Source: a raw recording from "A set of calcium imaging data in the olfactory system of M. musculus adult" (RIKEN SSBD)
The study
In vivo two-photon GCaMP imaging of the adult mouse olfactory system, from sensory neurons in the nose to mitral/tufted cells in the olfactory bulb. The experiments compare activity during nasal airflow and during odors at several dilutions.

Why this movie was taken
It is one trial of a series; another trial used benzaldehyde 1:2000. Here the stimulus is an increase in nasal airflow (rates unknown), under artificial sniffing, one cycle per 0.6 s (inferred). The tissue is olfactory bulb glomeruli, with label inferred to be in mitral/tufted cell dendrites; GCaMP variant not recorded. Both panels show the same 509 x 24 µm strip (0.66 µm per pixel, enlarged 3x). Top, gray: fluorescence. Bottom: dF/F against the mean of 36-41 s, with 4 µm blur: black no change, red +30%, yellow +80%, white +150% or more, blue -25%, cyan -50%. There are 264 frames, 0.106 s apart, each the mean of 3 scans, covering 36.0 to 63.9 s of a 70 s recording. Stimulus times are not recorded; onset near 43 s is inferred from sampled trials of the series, offset unknown. Motion and bleaching are not corrected, and detector offset is not subtracted. The trial was not chosen for its content and may be uneventful.

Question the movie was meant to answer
Does glomerular calcium change when nasal airflow is increased, and if so where, when and in which direction?

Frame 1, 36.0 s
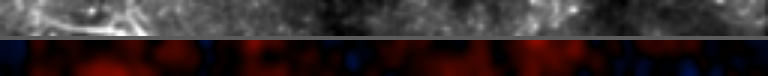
Olfactory sensory neurons of one receptor type send their axons to shared glomeruli in the bulb, where they release glutamate onto the apical tufts of mitral and tufted cells, and periglomerular and short-axon cells add inhibition. GCaMP, probably in those tufts, reports calcium entering during synaptic drive and spiking. In other work, many sensory neurons also respond to the mechanical force of airflow, so faster flow could excite some glomeruli even without odor, while local inhibition could suppress others. This trial tests which of these happens.

The network is now in its pre-stimulus state under artificial sniffing. The 509 µm strip is long enough to cross several glomeruli; mottled neuropil is broken by dim gaps, perhaps glomerular borders or vessels, and near one end bright, thin processes look like labelled dendrites. Calcium is modestly above the 36–41 s average in several patches, including the neuropil around those processes and a brighter territory farther along, while elsewhere it is near or slightly below average. The elevated patches may be tufts caught at an active phase of the 0.6 s sniff cycle, or spontaneous activity. One frame cannot separate these from noise, tissue movement or early bleaching, so this is the resting range that any airflow response must exceed.

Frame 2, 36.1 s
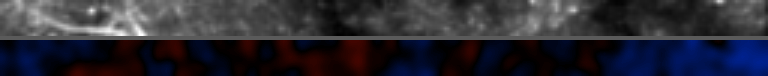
The network is still in its resting state, and most of the elevated patches seen at 36.0 s did not last. Within 0.1 s the brighter territory fell from about 7% above to its 36-41 s average, and the neuropil at the end far from the labelled dendrites dropped to roughly 10% below it. Only faint patches stay raised, mainly in the middle stretch and beside the dendrites.

Tufts leaving the active phase of a sniff would lose calcium like this. The speed does not rule it out: the common GCaMP6f decays in about 150 ms in cortical neurons (cited in PMC7378796), although the variant here is unknown. A small tissue displacement, from heartbeat or breathing, could also move dimmer neuropil into the focal plane, and one frame cannot separate the two. Inhibition of these glomeruli is possible but not supported by one frame. Resting fluctuation therefore spans both directions, and a real airflow response should last several frames and respect glomerular borders.

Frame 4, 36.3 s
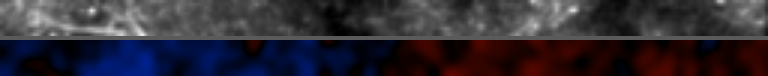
The network is still at rest, but its fluctuation now divides the strip in two. At 36.2 s nearly all the neuropil sat slightly below its average. One frame later the half far from the labelled dendrites rose to about 5% above it, including the end that had been low, while the dendrites dropped further, to roughly 10% below, and their neighbouring neuropil to about 5% below.

A sniff-driven burst of glutamate release could raise tuft calcium this quickly, and glomeruli can prefer different sniff phases; mitral and tufted cells are known to lock to different phases (PMC7378796). The two halves meet at the dim mid-strip gap, which is where a border between glomeruli would be expected. A slight tilt of the tissue through the focal plane could also raise one half and lower the other, although the dendrites keep the same shape and place. If sniffing drives it, the pattern should return about every 0.6 s. It is too brief and too early to count as an airflow response.

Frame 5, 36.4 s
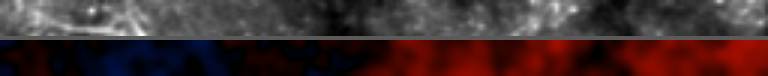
The far half of the strip is still gaining calcium: a second consecutive frame of rise takes it from roughly 5% to about 10-15% above average, strongest at the far end. The rise begins just past the dim mid-strip gap and is weak in the gap beside the bright territory. This fits tufts of neighbouring glomeruli better than a uniform brightening, although the unsubtracted detector offset also mutes dF/F in dim tissue.

A sniff-locked volley of sensory input, with GCaMP building over 0.1-0.2 s, is now a plausible cause. The dendrites and the neuropil beside them climb too, but from a low of about 10% and 5% below average to just under it. That may be the start of their own later rise, or a shared return of focus. Decay and recurrence near 0.6 s would favour sniffing. This still precedes the inferred airflow increase and belongs to the resting range.

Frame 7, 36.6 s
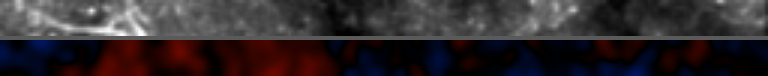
The resting pattern has reversed. The far half of the strip gave up its 10-15% rise within 0.2 s and is now at or just below average, while the dendritic fork and the neuropil on to the mid-strip gap climbed from just below average to about 5-10% above. The two halves crossed at 36.5 s, when both were mildly elevated, and the fork was already at its peak.

Tufts tuned to different sniff phases would alternate this way, the dendrite side following the far half by 0.1-0.2 s. One cycle earlier, at 36.0 s, the fork and the bright territory were both mildly raised, which is the state expected between 36.5 and 36.6 s, so the pattern already fits a 0.6 s rhythm. The fall is not too fast for a rapid indicator such as GCaMP6f. A rocking of the tissue through focus could still contribute, but the handover at the mid-strip gap favours glomeruli with separate sniff phases. An airflow response must outlast such swings.

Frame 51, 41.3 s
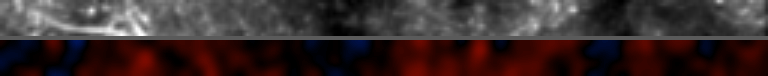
The glomerular network is still at rest, with no lasting gain or loss of calcium since 36.6 s. At 41.3 s most territories sit within about 5-7% of average, inside the range they already cover, and the dendrites and dim gaps keep their places.

The resting fluctuation itself is now clear, because it has returned every 0.60 s for about eight cycles. In the latest one the far end sinks over about 0.3 s to roughly 15% below average, then rebounds within 0.2 s to about 6% above; across the rest period its lows are 8-15% below and its peaks 6-15% above. The neuropil at the end beyond the dendrites moves with the far half. The fork and the neuropil on to the mid-strip gap form a second group, which lags by about 0.14 s, with abrupt phase changes at its two edges. Fast rise, slower fall and a constant lag suit tufts driven by each artificial sniff, with different phase preferences among glomeruli. The tissue also shifts sideways by only 0.1-0.2 µm, although focus changes cannot be excluded. A response to faster airflow should shift the average or enlarge these cycles.

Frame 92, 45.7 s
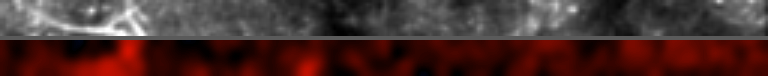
Calcium has risen with a sharp onset and now cycles around a higher mean across the sniff-locked territories. The fork and the neuropil toward the mid-strip gap changed first: at about 43.85 s they peaked near 21% and 12% above the 36-41 s average, about twice their resting peaks, while the far half was still completing an ordinary, rather weak cycle. At 44.2 s the far half and the end beyond the dendrites jumped within one frame to about 20-25% above average. Faster airflow arriving after the far half's sniff phase, but in time for the lagging group, would produce this order.

Since then the far end peaks near 30% and the bright territory near 20-25%, and their lows return only to about average instead of 8-15% below. At the far end the swing has grown from about 20% to 30% as the floor has risen. The end beyond the dendrites reaches about 17%. The lagging group gains less: the fork's mean is up about 6%, its neighbouring neuropil about 3%, and a small spot before the gap stays about 10% up. The 0.14 s lag is preserved, so the fork is at its peak now as the far half falls.

Stronger sensory neuron input, perhaps mechanosensory, would enlarge each volley and leave calcium incompletely cleared between sniffs. The dendrites have hardly moved, so slow drift does not explain a rise completed within one sniff; an abrupt focal shift is less easily excluded.

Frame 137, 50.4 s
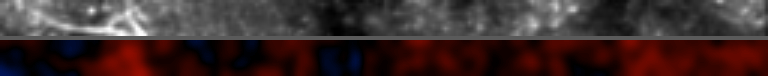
The far-half glomeruli still answer each sniff with a raised calcium peak, but the response is weakening at different rates along the strip. The far end peaks at about 25-27% above the 36-41 s average and the bright territory at about 20%, with lows near 4% and 1% below average, where both had touched it at 45.7 s. Their cycle means have slipped only modestly, from about 14% to 10% at the far end. The neuropil at the end beyond the dendrites has lost most of its gain: its peaks have fallen from about 17% to 6%, and its mean is nearly back to rest.

If airflow is still high, sensory neurons could be adapting, or periglomerular inhibition could be trimming release between sniffs. Unequal decline favours differences among glomeruli over a single loss of signal such as bleaching. The fork keeps a mean gain of about 3-4% and still peaks 0.14 s after the far half, while the neuropil toward the mid-strip gap is almost back at its resting mean and dips only slightly as the far half peaks. The small spot before the gap has faded too. The dendrites hold their places to within about 0.2 µm, which argues against large drift, though rhythmic focus change could still contribute.

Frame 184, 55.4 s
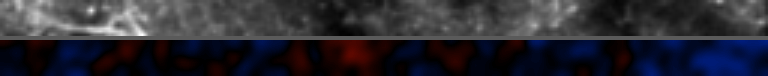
The glomeruli have lost a little more of their added calcium while still answering each sniff, so the response continues. The current frame catches the far half near its low point, and its contrast with 50.4 s is mostly sniff phase. Over the latest cycle the far end sinks to about 8% below the 36-41 s average, near its shallower resting lows, and the bright territory to about 2% below. Peaks reach only about 15% in both, down from about 27% and 19% at 50.2 s, but the bright territory's mean is still 5-7% up and the far end's about 5%.

Calcium climbs within 0.2 s and falls over about 0.3 s. The fork still peaks 0.14 s later and keeps a mean gain of about 3-4%, so the phase difference survives while both groups remain raised.

Sensory drive is probably waning through adaptation, though airflow may also have changed. In other work, habituation of bulb glomeruli to prolonged odor arose mainly in the sensory neurons (PMC4585128). Bleaching alone would have lowered the unresponsive neuropil as well, and that has stayed at its resting mean. The tissue has begun to drift by 0.2-0.4 µm, so focal change could contribute to the decline.

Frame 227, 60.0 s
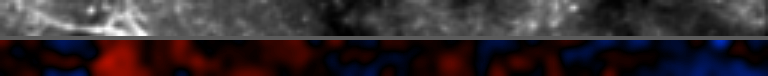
The raised calcium has ended, and the end was nearly as abrupt as the beginning. After a last strong sniff at 55.6 s, with peaks of about 16-19% in the far half, the bright territory's peak fell to about 8% at 56.3 s and 4% at 56.9 s, and its low dropped from about 2% to 9% below average. The far end followed about one sniff later. A fall over two or three sniffs, after twelve seconds of slow decline, points to airflow returning to its resting rate rather than to adaptation or bleaching.

The far half now cycles at or somewhat below its resting range. At the far end, lows reach about 15% below average and peaks only 3-9% above. The neuropil at the end beyond the dendrites dropped below its resting average at the same transition, by about 6-10%, so part of the fall may be a true after-effect, such as lingering inhibition or fatigued sensory input. However, the tissue has moved by roughly 0.5-0.7 µm, which can also lower dF/F.

The fork still peaks 0.14 s after the far half, at about 11% above average. That is only slightly above its resting peaks and no higher than during the response, so it shows no late gain.

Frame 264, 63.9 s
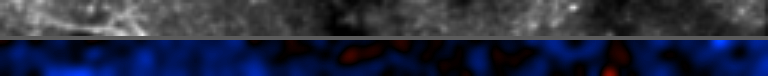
The glomeruli continue sniff-locked cycling at about their resting size, without the added calcium seen after the inferred airflow increase. In the latest cycle, from a low about 10-15% below average, the far half climbs within 0.2 s to only about 5-9% above, then falls back over about 0.3 s. That is much the same as at 60.0 s, and the far end's 0.6 s swing is back to its resting size, so both the raised floor and the enlarged swing are gone. The rise still begins at an abrupt edge just past the mid-strip gap, which suits separate glomeruli better than focus alone.

The fork again peaks about 0.1-0.2 s later, at about 6% above average, within its resting range. The far end's mean has kept sinking, to about 8% below average, while the neuropil toward the mid-strip gap is only 1-2% below. Bleaching should lower both by a similar fraction, so it explains little of this. The tissue has now slid by about 0.7 µm around the dendrites and 1 µm in the far half, and drift probably explains much of the late loss.

Overall, airflow probably raised calcium modestly and reversibly, most in the far half and less around the fork, with no convincing suppression while it lasted. Unknown stimulus times and uncorrected motion leave this provisional.

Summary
Sensory neurons sharing a receptor converge on glomeruli, where glutamate drives mitral/tufted dendrites under local inhibition. Here GCaMP, probably in those dendrites, shows calcium cycles of 0.60 s in two groups. The far half and the end beyond the dendrites peak together; the fork and the neuropil up to the mid-strip gap follow 0.14 s later, before, during and after the response. At rest the far end swings from about 8-15% below average to 6-15% above. The fork group rises first, at about 43.8 s, and the far half and near end jump at 44.2 s. Far-end peaks then reach about 30% over lows near average, so both the floor and the swing increase. The peaks decline over about twenty cycles, and the response collapses over two or three sniffs between about 56 and 57 s. The 55.4 s frame shows a trough within the raised period. Afterwards both ends cycle somewhat below rest, while the tissue drifts by up to about 1 µm.

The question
Calcium very probably increases with airflow, modestly and reversibly, from about 43.8-44.2 to 56-57 s. The mean gain early in the response is about 12-14% at the far end and in the bright territory, about 10% at the near end, which fades by 50 s, 4-6% at the fork, which lasts, and 3% in the neuropil beside the fork, which soon fades. Sharp onset and offset argue against bleaching or slow drift. The sideways rhythmic movement did not grow with the calcium swing, although focus was not measured. No territory is suppressed during the raised period. Suppression would have been visible: in the benzaldehyde trial of the same strip, the fork and its neighbouring neuropil fell about 6-16% below rest and almost stopped cycling while the far half rose strongly. Airflow and that odor therefore push the fork in opposite directions. Unrecorded stimulus times and a single airflow trial prevent a firm causal claim.

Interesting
1. Far-end calcium is maximal within the first few sniffs, then declines for 12 s, while the near end fades within about 6 s and the fork barely fades. The unequal decline is fairly certain and bleaching is minor, because unresponsive neuropil stays within about 2% of rest. Its cause is not known. Adapting mechanosensory neurons or presynaptic inhibition are candidates; habituation to prolonged odor was mainly peripheral in other work (PMC4585128). Imaging sensory axons and tufts together, with GABA-B blockade and several airflow rates, would separate them.

2. Calcium at both ends falls below its resting average at or soon after the response ends. The near end drops within a few sniffs and also undershoots after the benzaldehyde response, which favours post-stimulus inhibition or sensory fatigue there. The far end's slow sinking to 63.9 s runs alongside tissue drift, so focal change is at least as likely. Confidence is low to moderate. A calcium-insensitive reference dye, blank trials and a longer recovery would test this.

3. The fork group lags the other territories by a constant 0.14 s, with abrupt phase edges. Movement is an unlikely main cause, because in the benzaldehyde trial the fork's cycles nearly vanished while the far half's grew. Glomeruli probably carry different sniff phases, which could help encode input; mitral and tufted cells also lock to different phases (PMC7378796). Confidence is fairly high for the lag, lower for its origin. Shifting the sniff rate and recording sniff phase would test whether the lag is fixed in time or in phase.

